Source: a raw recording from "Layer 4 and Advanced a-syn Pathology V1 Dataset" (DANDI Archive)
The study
Alpha-synuclein preformed fibrils, which seed Lewy-like aggregates, were injected into mouse primary visual cortex (V1), and neuronal calcium was imaged there in vivo months later. The file does not say whether this mouse received fibrils or was a control.

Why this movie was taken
It is one of many runs collected to follow layer 4 activity 3-6 months after injection; this one is at 4 months. It is labelled DG, read as drifting gratings; stimulus times are not stored. Live Scnn1a-Cre:GCaMP8s mouse, two-photon imaging. GCaMP8s, mainly in layer 4 excitatory neurons, brightens when they fire; it does not label aggregates. Left: fluorescence, fixed contrast. Right: dF/F of the same field against each pixel's 30th percentile in this clip, black 0% to white +50%; fine speckle is noise and embossed edges are tissue motion. Raw rate 10 Hz, 4 frames averaged, so 0.4 s per movie frame; 150 frames, 0-59.6 s, an excerpt (raw frames 492-1091 of 1500). Rigidly aligned, smoothed, resized from 512 to 320 px; bleaching not corrected. No spatial scale; the picture may be rotated or mirrored. Not chosen for its content, so it may be uneventful.

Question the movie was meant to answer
Which cells, if any, change in fluorescence during the run, when, where, and are any changes shared between cells?

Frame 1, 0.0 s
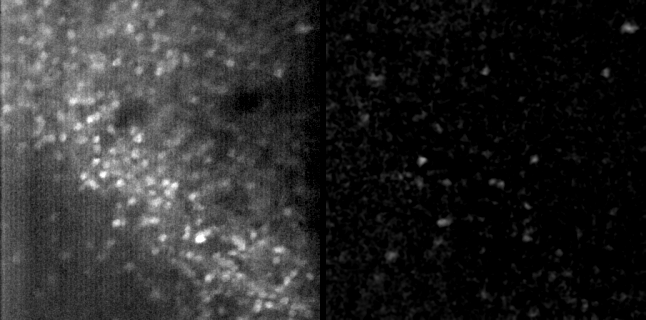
These are excitatory neurons of primary visual cortex, mostly layer 4, seen in a living mouse through the calcium sensor GCaMP8s. Layer 4 is a main target of visual thalamus: thalamic axons, amplified by local recurrent excitation and restrained by inhibitory interneurons, drive these cells to spike. Spikes open voltage-gated calcium channels, and the sensor brightens quickly, then fades over hundreds of milliseconds as calcium is cleared, so 0.4 s frames blur individual spikes into bursts. In healthy V1, drifting gratings recruit subsets of cells according to orientation and direction. The wider study asks whether seeded alpha-synuclein pathology changes such activity; this animal's treatment is unknown, and aggregates are not visible here.

Labelled somata crowd into an oblique band, with dimmer cells and neuropil on one side and few on the other, probably because expression is uneven or the plane cuts the layer at a tilt. Dark patches among them are probably vessels or their shadows. Resting brightness partly reflects sensor expression, so bright cells need not be firing. The network is now in a sparse, low-activity state: only scattered soma-sized spots, including two adjacent ones, rise modestly above baseline, while most cells, including most of the bright band, sit near theirs. One frame cannot show whether these are onsets or decaying transients.

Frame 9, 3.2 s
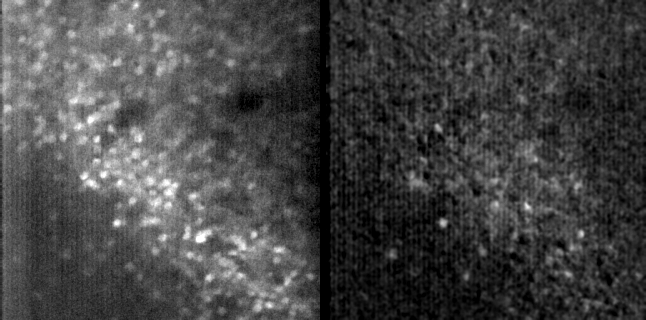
The network moves from sparse firing to a weak, broader rise shared by many cells and the surrounding neuropil. Most of the spots seen at the start fade within about a second, so they were probably the tails of earlier bursts. The exception is a soma at the sparse edge of the band: it climbs to a peak at 1.2-2.0 s and is still raised, though weaker, at 3.2 s. That outlasts a single brief GCaMP8s transient, so it probably fired repeatedly.

From 1.6 s dF/F lifts across the labelled tissue, less on the poorly labelled side, while different somata take brief turns: one at the field's far edge peaks at 2.0 s, and several in and beside the band stand out at 2.8 s. Shared thalamic or recurrent input, or arousal, could produce this, but so could a small focus shift. The extra lift at 3.2 s is partly motion, given its embossing and stripes. Without stimulus times, a grating response cannot be claimed.

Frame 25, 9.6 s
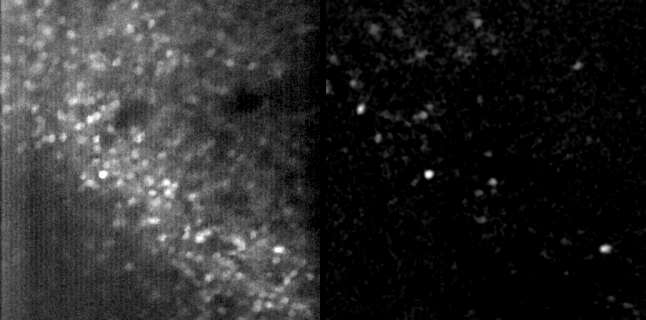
The network shifts from a weak shared lift to distinct bursts in changing sets of somata, and by 9.6 s only a few neurons stand out. The sparse-edge soma fades by 5.2 s, as does a cell beyond the band that flashed at 3.6 s. Two neighbouring somata beside the band are strong from about 5.6 to 7.2 s and then decline over the next 2-3 s. A soma near the band's end, raised since about 5 s, weakens at 8.0 s, is bright again at 8.8-9.2 s and fades by 9.6 s, so it probably fired repeatedly.

At 7.2 s several somata in the dimmer labelled tissue jump together with raised neuropil, and most fade by 8.4 s. At that moment another set switches on within one frame, several near the band's near end and one across the dimmer tissue, although the diffuse signal is falling. Joint onsets like these suggest common input. The tissue also shifts sideways here, but round somata that stay bright for about a second are better explained by firing. At 9.6 s the diffuse signal collapses while one band soma is brightest. That collapse could be reduced neuropil activity or a focus shift, since it spans the field.

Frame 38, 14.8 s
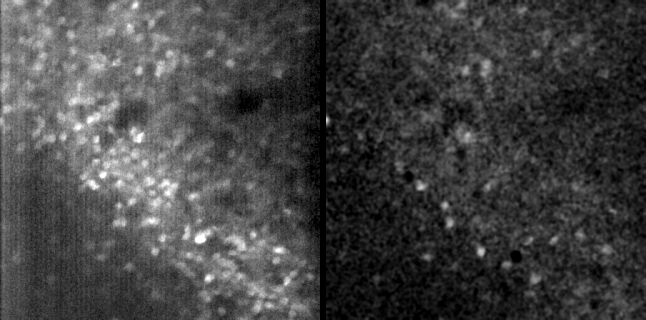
The network goes from isolated bursts to a weak lift across the field. The band soma that was brightest at 9.6 s and the one near the band's end fade by 11.2 s, as expected when firing stops and calcium is cleared. A neuron in the dimmer labelled tissue then appears at 11.2 s, is very bright at 11.6-12.0 s and is weak by 13.2 s. It begins during a small diffuse lift but stays bright at 12.0-12.4 s, when the surrounding signal falls below baseline, so this was probably its own firing rather than a field-wide shift.

At 13.2 s the neuropil lifts again, less on the poorly labelled side, and about a dozen somata step up in the same frame. They include several along the sparse edge that stay raised through 14.8 s, and a soma with a raised surround near the band's vessel-like dark patch, brightest at 13.6 s and still raised at 14.8 s. Shared input would explain so joint an onset. Round dark holes, where cells have dropped below baseline, now sit among the sparse-edge somata, so a focus shift moving some cells into the plane and others out could contribute.

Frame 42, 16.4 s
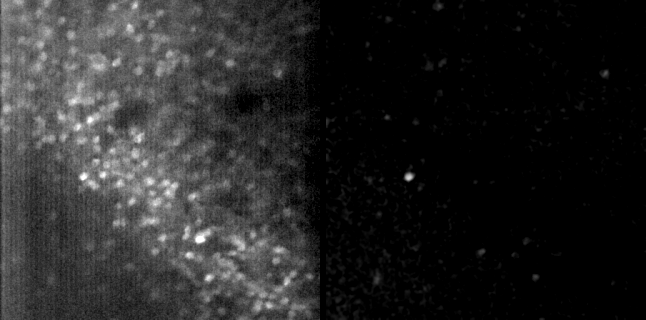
The network drops back to a near-silent state, leaving one neuron clearly raised. That neuron, on the sparse edge of the band, was one of the dark holes at 14.8 s. It rises by 15.6 s, peaks at 16.0 s and is still strong at 16.4 s, while the adjacent soma that was already raised fades. A focus shift could explain its climb out of the hole and this exchange with its neighbour. Its continued brightness while the surrounding signal collapses favours a burst, probably several spikes, but does not exclude movement.

Elsewhere activity is brief. The soma near the vessel-like patch falls to about half by 15.2 s, ending a rise of roughly 2 s, and a neuron in the dimmer labelled tissue flashes at 15.2 s, weakens at 15.6 s and is gone by 16.0 s. Between 15.6 and 16.4 s the diffuse signal falls in two steps, more in labelled tissue than on the sparse side, much as at 9.6 s. Withdrawal of shared input could do this, but so could a focus shift.

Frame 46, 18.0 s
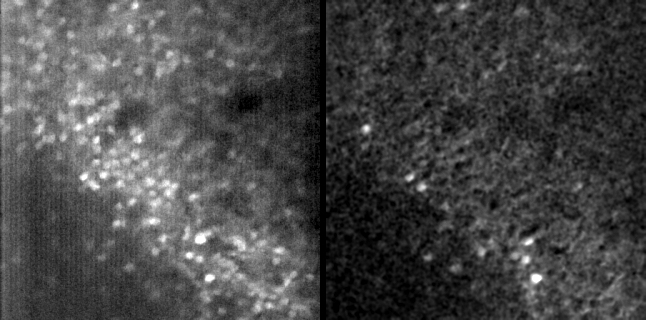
The network leaves its near-silent state as a few layer 4 neurons burst, each on its own time course. Two somata toward the end of the band, only faintly raised at 16.4 s, jump together by 16.8 s. One then fades over the next second, as expected when spiking stops and calcium is cleared. The other brightens further by 17.2 s and stays strong through 18.0 s, also in raw fluorescence, so it probably keeps firing. The joint onset could reflect shared input, but one coincidence cannot show it. Because the surrounding signal stays low until 17.6 s, a field-wide focus shift is a poor explanation for this pair.

The sparse-edge neuron from 16.4 s declines through 17.6 s, which fits a decaying burst. Another soma farther along that edge appears at 17.6 s and strengthens. At 18.0 s the labelled tissue lifts abruptly and more somata stand out, but dark-edged embossing means movement probably contributes, so these newest rises are less certain.

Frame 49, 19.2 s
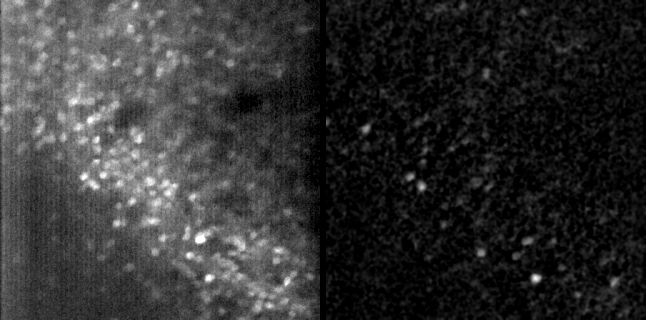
The network falls from a short shared lift back to sparse activity, while a few neurons stay raised. The lift persists at 18.4 s, when several dim somata join in and around the band, then weakens by 18.8 s and is nearly gone at 19.2 s. Most of those late joiners fade with it, so they may reflect brief shared input or tissue moving through the plane; embossing in the band at 18.4-18.8 s keeps movement likely.

The strong soma toward the band's end remains the brightest and weakens only by 19.2 s. More than 2 s of elevation suggests repeated spiking, now probably slowing or stopped as calcium is cleared. Its nearby neighbour fades by 18.8 s, whereas another soma on the sparse edge is clearest at 18.4-18.8 s and still visible at 19.2 s. The adjacent sparse-edge pair and the soma farther along also dim but persist. These unequal decays favour cell-specific firing, although falling neuropil signal probably contributes to their common dimming.

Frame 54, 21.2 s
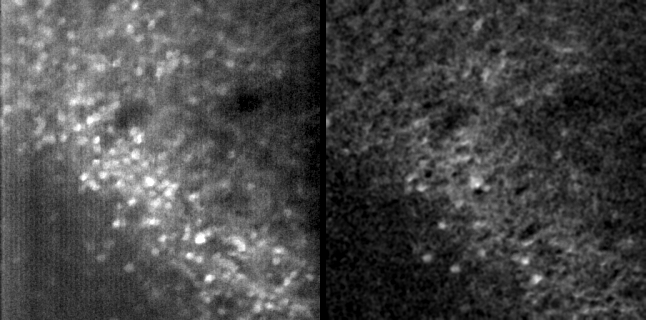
The network runs down to its quietest state so far, then lifts abruptly within one frame. From 19.2 to 20.8 s the leftover bursts decay one by one: the soma farther along the sparse edge is nearly gone by 19.6-20.0 s, while the strong soma toward the band's end dims stepwise and is still weakly raised, by about 20%, at 20.8 s. In the sparse-edge pair, the brighter neuron fades first and its neighbour outlasts it. Unequal declines fit calcium clearance after spiking stops at different times, with the falling neuropil signal adding to the dimming.

At 21.2 s the labelled tissue rises together, much less on the sparse side. Shared input or arousal could do this, but embossing and new dark holes show that the tissue also moved. The brightest band soma borders a dark patch, so its firing is uncertain. Two isolated somata on the sparse side brighten without obvious dark partners, making firing more plausible there, though a focus shift remains possible.

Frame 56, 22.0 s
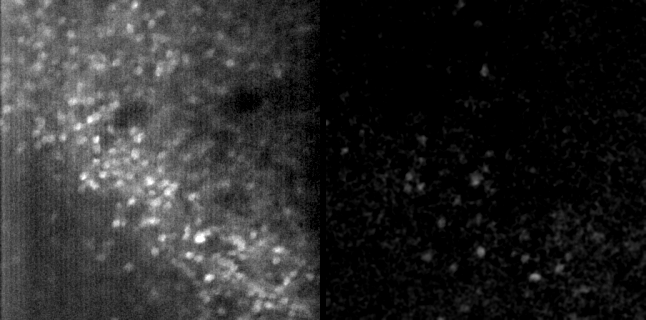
The network's shared lift collapses within 0.8 s, exposing a sparse set of neurons still above baseline. The drop begins at 21.6 s and by 22.0 s takes the dimmer labelled tissue to or below its baseline, while weak neuropil signal lingers around the band's far end. Loss of shared input could cause this unaided, because GCaMP8s fluorescence in mouse V1 halves in a median of about 0.14 s after a visual stimulus ends [PMC10060165]; a focus shift is not needed, though not excluded.

The band soma that bordered a dark patch at 21.2 s stays raised through both frames, as does a small group at the band's sparse edge. Persistence after most of the embossing has gone makes firing more plausible than it seemed then. A neuron in the dimmer labelled tissue stands out at 21.6 s and is weaker but visible at 22.0 s. The two isolated sparse-side somata fade, which fits brief bursts. In contrast, a soma nearer the band, faint at 21.2 s, holds its signal at 22.0 s while its surroundings darken, so it probably fired later or longer.

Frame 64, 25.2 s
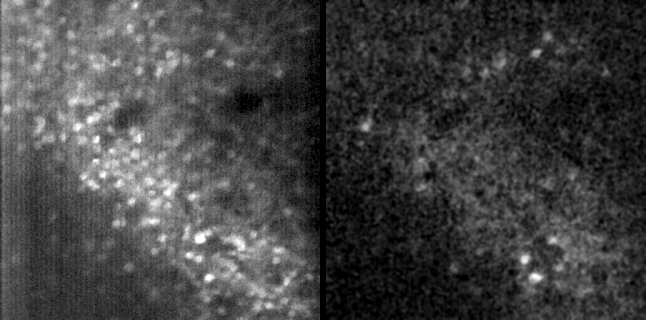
The network alternates between near-silence and weak shared lifts, while two neurons in the dimmer labelled tissue give the clearest separate bursts. The first, the same neuron that burst near 11.6 s, appears strongly at 23.6 s and stays bright at 24.0 s, when almost everything else falls to or below baseline. By 24.8 s it has nearly faded, while another neuron farther toward the field's edge is bright, only to weaken by 25.2 s. With the surroundings dark, these brief, staggered rises fit independent spiking followed by calcium clearance better than a field-wide focus shift. In the band, one soma weakly raised at 22.0 s brightens at 22.8 s, persists through 23.6 s and is almost gone at 24.0 s.

At 25.2 s the labelled tissue lifts abruptly, less on the poorly labelled side. Two neighbouring somata toward the band's end, weakly raised at 22.0 s, brighten strongly, and the first bursting neuron rises again. About twenty somata rise in this frame and few fall, which favours shared recruitment, but nearby dark holes indicate movement, so single onsets are uncertain.

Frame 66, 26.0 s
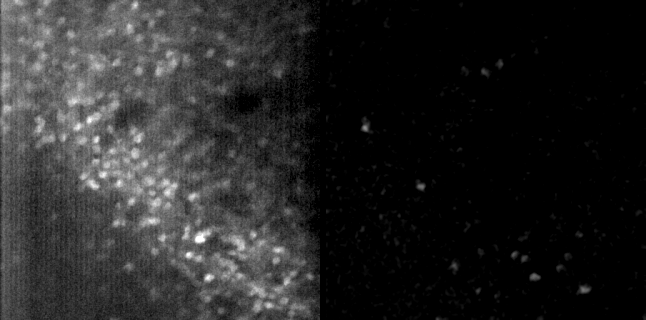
The network's shared lift collapses over two frames, leaving about a dozen weakly raised neurons. The fall begins at 25.6 s and by 26.0 s takes nearly all the neuropil to or below baseline, including the sparse side. Withdrawn shared input is enough to explain it, since GCaMP8s can lose most of its signal in 0.8 s; a focus shift could add to it but is not required.

Neurons do not all follow the lift. As it weakens at 25.6 s, a sparse-edge band soma brightens sharply and another near the band's far end appears; both remain visible at 26.0 s, so they probably fired later than the group. The two strong somata from 25.2 s dim but persist after the surrounding embossing has gone, making real firing more plausible than it seemed. Beside one of them, a faint soma becomes as bright as its fading neighbour. In the dimmer labelled tissue, the brightest neuron at 25.2 s nearly disappears, while a few others nearby outlast it. The falling background probably exaggerates the common dimming, so calcium clearance alone cannot be timed here.

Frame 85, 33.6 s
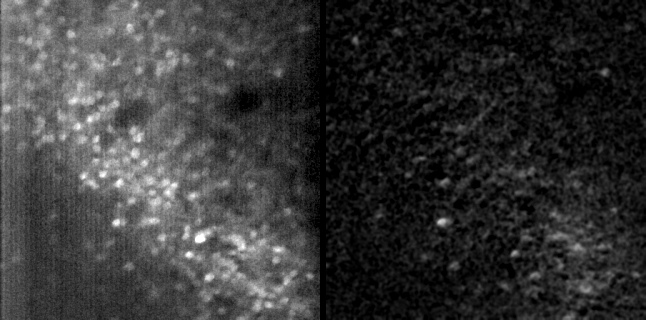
The network recruits a few layer 4 neurons strongly and in sequence, giving some of the clearest bursts so far. Along the band's sparse edge, two well-separated somata, visible at 27.2 s, become very bright by 28.4 s, also in raw fluorescence, while almost all neuropil stays dark. A field-wide focus shift cannot easily explain that, so both probably fired repeatedly. From 29.2 s one begins to dim while the other keeps its brightness, but both stay clearly raised until 31.6 s, some 4 s in all, and are weak by 32.4 s, consistent with spiking ending and calcium being cleared.

At 29.2-29.6 s the neuropil lifts broadly, a third sparse-edge soma brightens strongly, and the neuron at the band's end, weak at 28.4 s, rises again. Shared input could contribute. An isolated neuron in the dimmer tissue appears only at 30.8 s and is strongest at 31.2-31.6 s, favouring separate drive. A short second lift at 31.6 s brings up another cell near the field's corner and collapses by 32.0 s.

After near-silence at 32.4 s, the third soma brightens again at 33.2-33.6 s. Diffuse signal also rises around the band's far end: perhaps local neuropil activity, but its streaked texture suggests movement.

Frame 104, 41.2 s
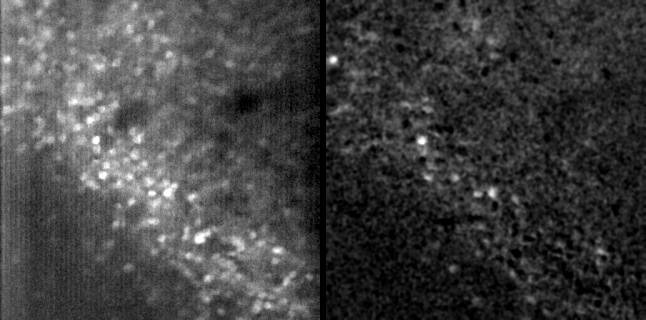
One band neuron activates three times with growing strength, while other cells fire only briefly. It brightens at 34.4 s and again at 35.6-36.0 s, each time during a broad lift, and dims between, to a weak signal at 36.8-37.2 s. From 37.6 s it is very bright through 39.2 s, weaker at 40.0-40.4 s and strong again by 41.2 s. This last activation outlives the neuropil's rise and collapse, so sustained or repeated spiking is far likelier than a focus shift. At 37.6 s a thin curved process seems to leave the soma, possibly a dendrite carrying spike-evoked calcium, though seen only once.

The near-silence at 36.4 s is the latest of several about 4 s apart (12.4, 16.4, 20.4, 24.4, 28.8 and 32.4 s), each followed within about 1-2 s by a broad rise. A repeating visual stimulus could pace this, but none is recorded.

The third sparse-edge soma from 33.6 s fades by 36.0 s. Two neurons in the dimmer tissue stand out at 40.0 s, and another at that tissue's edge from 40.4 s. A soma farther along the band is very bright at 40.4-40.8 s against dark surroundings, so it probably fired; at 41.2 s it fades as its neighbour rises. Dark holes at 40.0-41.2 s show tissue displacement too.

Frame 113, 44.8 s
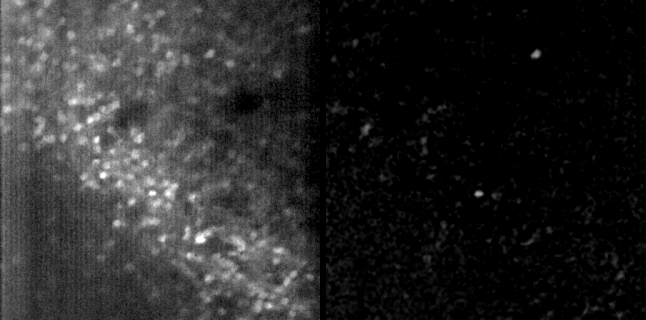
The network settles from a weak shared lift into near-silence, with a few neurons firing in turn. The long-active band neuron ends its activation: still bright at 41.6 s, it dims by 42.4 s and is barely visible at 44.8 s, as expected when spiking stops and calcium is cleared.

The two neighbouring somata farther along the band hand over. The first, brightest at 40.4-40.8 s, drops to a faint signal by 41.6 s. The second becomes very bright by then and stays so through 43.6 s, long after the neuropil has collapsed, making repeated firing likely. It has declined to about half by 44.8 s but is still clearly raised.

In the dimmer tissue, the edge neuron wanes from 42.0 s as another bursts, peaking at 42.4 s and nearly gone by 44.4 s. A third, isolated neuron, the one that burst near 11.6 and 23.6 s, is bright at 43.2-44.0 s, also in raw fluorescence, then weakens. A dimmer cell beyond it flashes at 43.6 s and is gone by 44.8 s, too little overlap to show shared drive. These staggered bursts against dark surroundings favour cell-specific firing.

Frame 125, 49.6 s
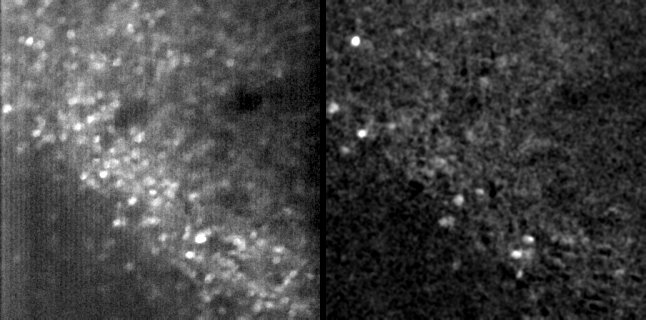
The network leaves near-silence as several neurons burst in overlapping sequence, then rises broadly from 49.2 s. The isolated neuron in the dimmer tissue is almost gone by 45.6 s, as calcium clearance predicts, whereas the band soma that was strongest at 42-44 s keeps a weak, declining signal to the end of this interval. A soma at the band's near end is bright by 46.0 s, weakens at 48.4 s and brightens again at 49.6 s, suggesting renewed firing. At 47.2 s one neuron in the dimmer tissue and one on the sparse edge are bright together, also in raw fluorescence, during a small neuropil lift. They then diverge: the first fades by 48.8 s, while the second dips and partly recovers.

Toward the band's far end, one soma rises at 47.6 s and a neighbour at 48.4-48.8 s; both strengthen by 49.6 s. Their staggered onset, beginning against dark neuropil, favours firing, perhaps with shared local drive. Two neurons near the dimmer tissue's outer edge stand out at 49.6 s, one of them strongly. Shared input or arousal could explain the broad lift, but dark holes and embossing show movement contributes.

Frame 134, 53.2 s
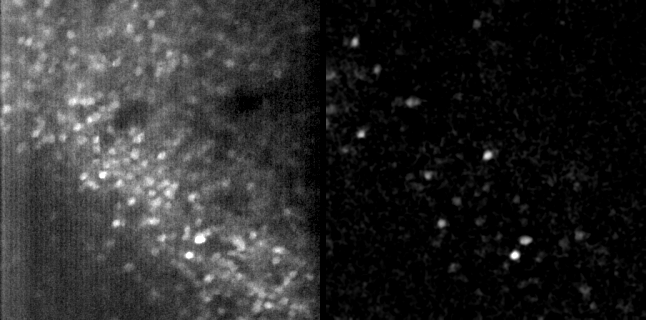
The network keeps a small set of neurons firing through two brief shared lifts, the second of which recruits others together. Toward the band's far end, the two neighbouring somata that rose in turn now differ. One becomes very bright by 50.4 s, also in raw fluorescence, stays so at 51.2 s as the neuropil collapses, and declines only at 53.2 s. The other weakens through 52.0 s but is very bright again from 52.4 s and brightest in the field at 53.2 s, so it probably resumed spiking. Neither returns to baseline. Being neighbours does not mean they share all their drive.

The neuron at the dimmer tissue's outer edge outlasts the same collapse, suggesting repeated firing, then weakens. The band's near-end soma dims by 52.0 s and is fully bright again at 52.4 s.

At 52.4 s many somata in and beside the band rise within one frame with the band's neuropil; one beside the band goes from baseline to very bright. Many rise and few fall, so shared input explains this better than a focus shift. A thin curved strand near that soma could be a dendrite. The lift is gone by 53.2 s, yet several somata remain, which favours firing.

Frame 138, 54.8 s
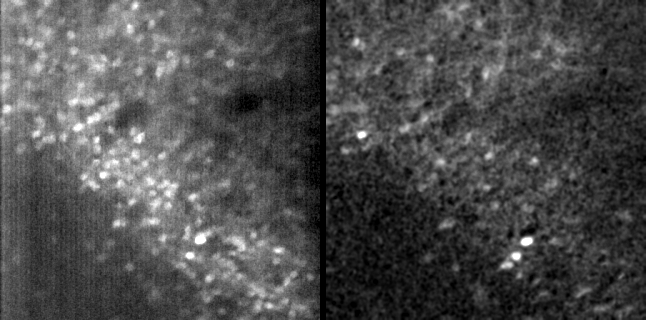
The network runs down to near-silence at 54.0 s while a few neurons keep firing, then lifts broadly over two frames. The neuron beside the band that was strong at 53.2 s dims to about half by 54.0 s and then holds there, so its spiking slowed rather than stopped; several others from the brief lift are lost sooner. The two neighbours toward the band's far end stay bright even as the neuropil reaches its lowest, so both probably keep spiking. The band's near-end soma also persists and is brighter at 54.8 s, suggesting renewed firing.

The diffuse rise begins at 54.4 s, clearest around the middle and far end of the band and without obvious embossing, so shared input is plausible. By 54.8 s it spans the labelled tissue, less on the sparse side, but oblique streaks and a dark rim beside one far-end neighbour show that the tissue has moved. The pair's extra brightening and the elongated spot newly beside it are therefore uncertain.

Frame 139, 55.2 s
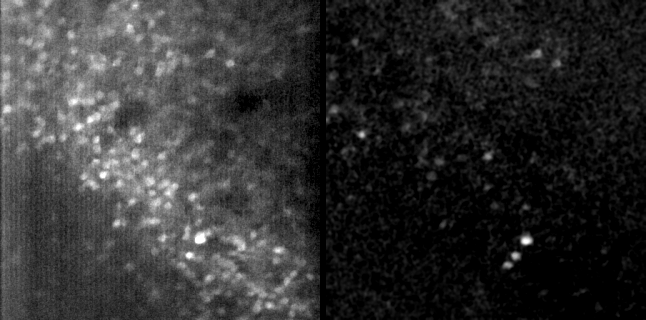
The network's broad lift collapses within one 0.4 s frame, leaving a few neurons above baseline. Neuropil falls to or below baseline over much of the field, most deeply around the band's far end. Lost shared input could do this alone, since GCaMP8s halves in a median of about 0.14 s after visual stimuli in mouse V1 [PMC10060165], but movement was visible a frame earlier, so a focus change may add to it.

The two far-end neighbours stay bright, one of them very bright in raw fluorescence too, so that one probably still spikes; the other dims. The elongated spot beside them, doubtful at 54.8 s, is now a compact soma-like signal that outlasts the lift, making firing more plausible. The band's near-end soma weakens but persists, and another band soma nearly holds its level while its surroundings darken. In the dimmer tissue, two neighbouring neurons now stand out, one also newly visible in raw fluorescence. They may have begun firing, though movement into the plane remains possible.

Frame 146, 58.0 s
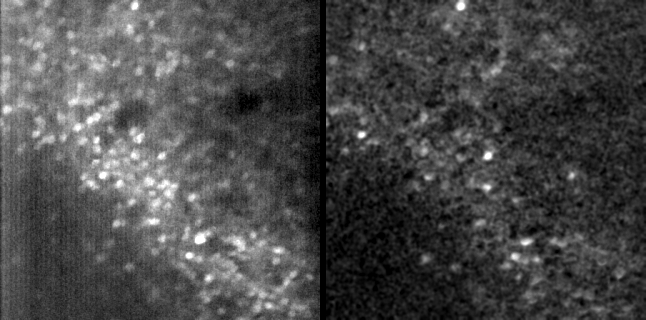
The network runs down to near-silence, then lifts broadly again as another set of neurons brightens. In the dimmer tissue, one of the two neighbours seen at 55.2 s, the isolated neuron that burst near 11.6, 23.6 and 43.2 s, peaks alone at 55.6 s and is weak by 56.0 s, while the other stays faint. That brief, one-sided rise against dark surroundings favours a burst of its own. The spot beside the far-end pair is almost gone by 55.6 s, so its activity, if real, was brief. The pair outlasts it: one dims from 55.6 s, the other is still bright at 56.8 s, and both remain clearly raised at 57.2 s, so spiking has slowed in one but probably not stopped in either.

Weak neuropil signal around the band's far end at 57.2 s precedes the field-wide rise at 57.6 s. A neuron at the dimmer tissue's outer edge, faint since 54.8 s, then brightens sharply and stays strong, also in raw fluorescence, making firing likely. By 58.0 s several band somata and the near-end soma brighten, perhaps through shared input, but streaks and the pair's distorted outlines show movement contributes. A curved strand in the dimmer tissue could be a dendrite or a displaced edge.

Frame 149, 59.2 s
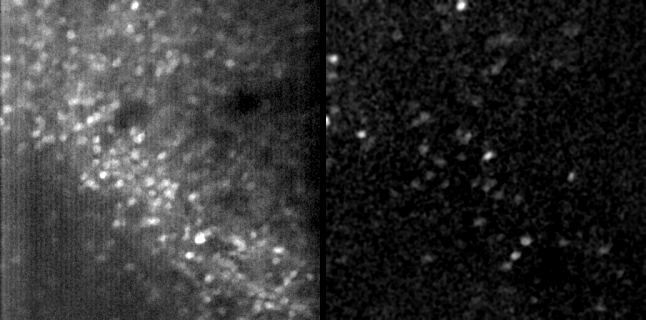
The network's shared lift collapses again, leaving a scattered set of neurons firing separately. The lift is still present at 58.4 s, with embossing along the band. It weakens at 58.8 s, and by 59.2 s neuropil has fallen toward or below baseline, most deeply near the band's far end. Lost shared input followed by calcium clearance is fast enough to explain this, though a focus shift could contribute.

The far-end pair, distorted through 58.4 s, is again two compact somata that outlast the lift, so firing that continues from before the lift is likelier than movement. The neuron at the dimmer tissue's outer edge stays strong, probably still spiking, while a bright band soma weakens only at 59.2 s. An isolated cell in the dimmer tissue, already up at 58.0 s, peaks at 58.8 s and then fades, which fits a brief burst. Another, near the field border, strengthens by 58.8 s and persists, though movement into view is possible there. Their unequal timing favours cell-specific firing over a single shared event.

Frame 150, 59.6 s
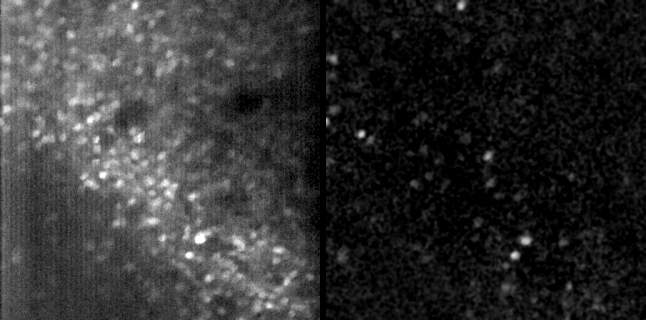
The network ends the excerpt running down, with only a few neurons clearly above baseline. Diffuse signal falls further in the dimmer labelled tissue, and most weakly raised somata fade with it, so calcium clearance and the falling background probably both contribute. The isolated cell there almost disappears. The outer-edge neuron and the band soma away from the pair dim but persist, probably as their firing slows. The far-end pair brightens slightly and the band's near-end soma holds its level, so they probably still spike. A faint soma beside the near-end one becomes clearer, too weakly for one frame to establish firing.

Across the clip, sparse bursts with separate time courses are the clearest neuronal activity, but activity is also shared: broad lifts in which many more somata rise than fall come back on a cycle of about 4 s, which residual sideways tissue shift does not follow. A repeating visual stimulus is the likeliest pacemaker, although movement distorts single frames and a focus change cannot be excluded. Without stimulus times or treatment identity, neither grating tuning nor an effect of alpha-synuclein pathology can be inferred.

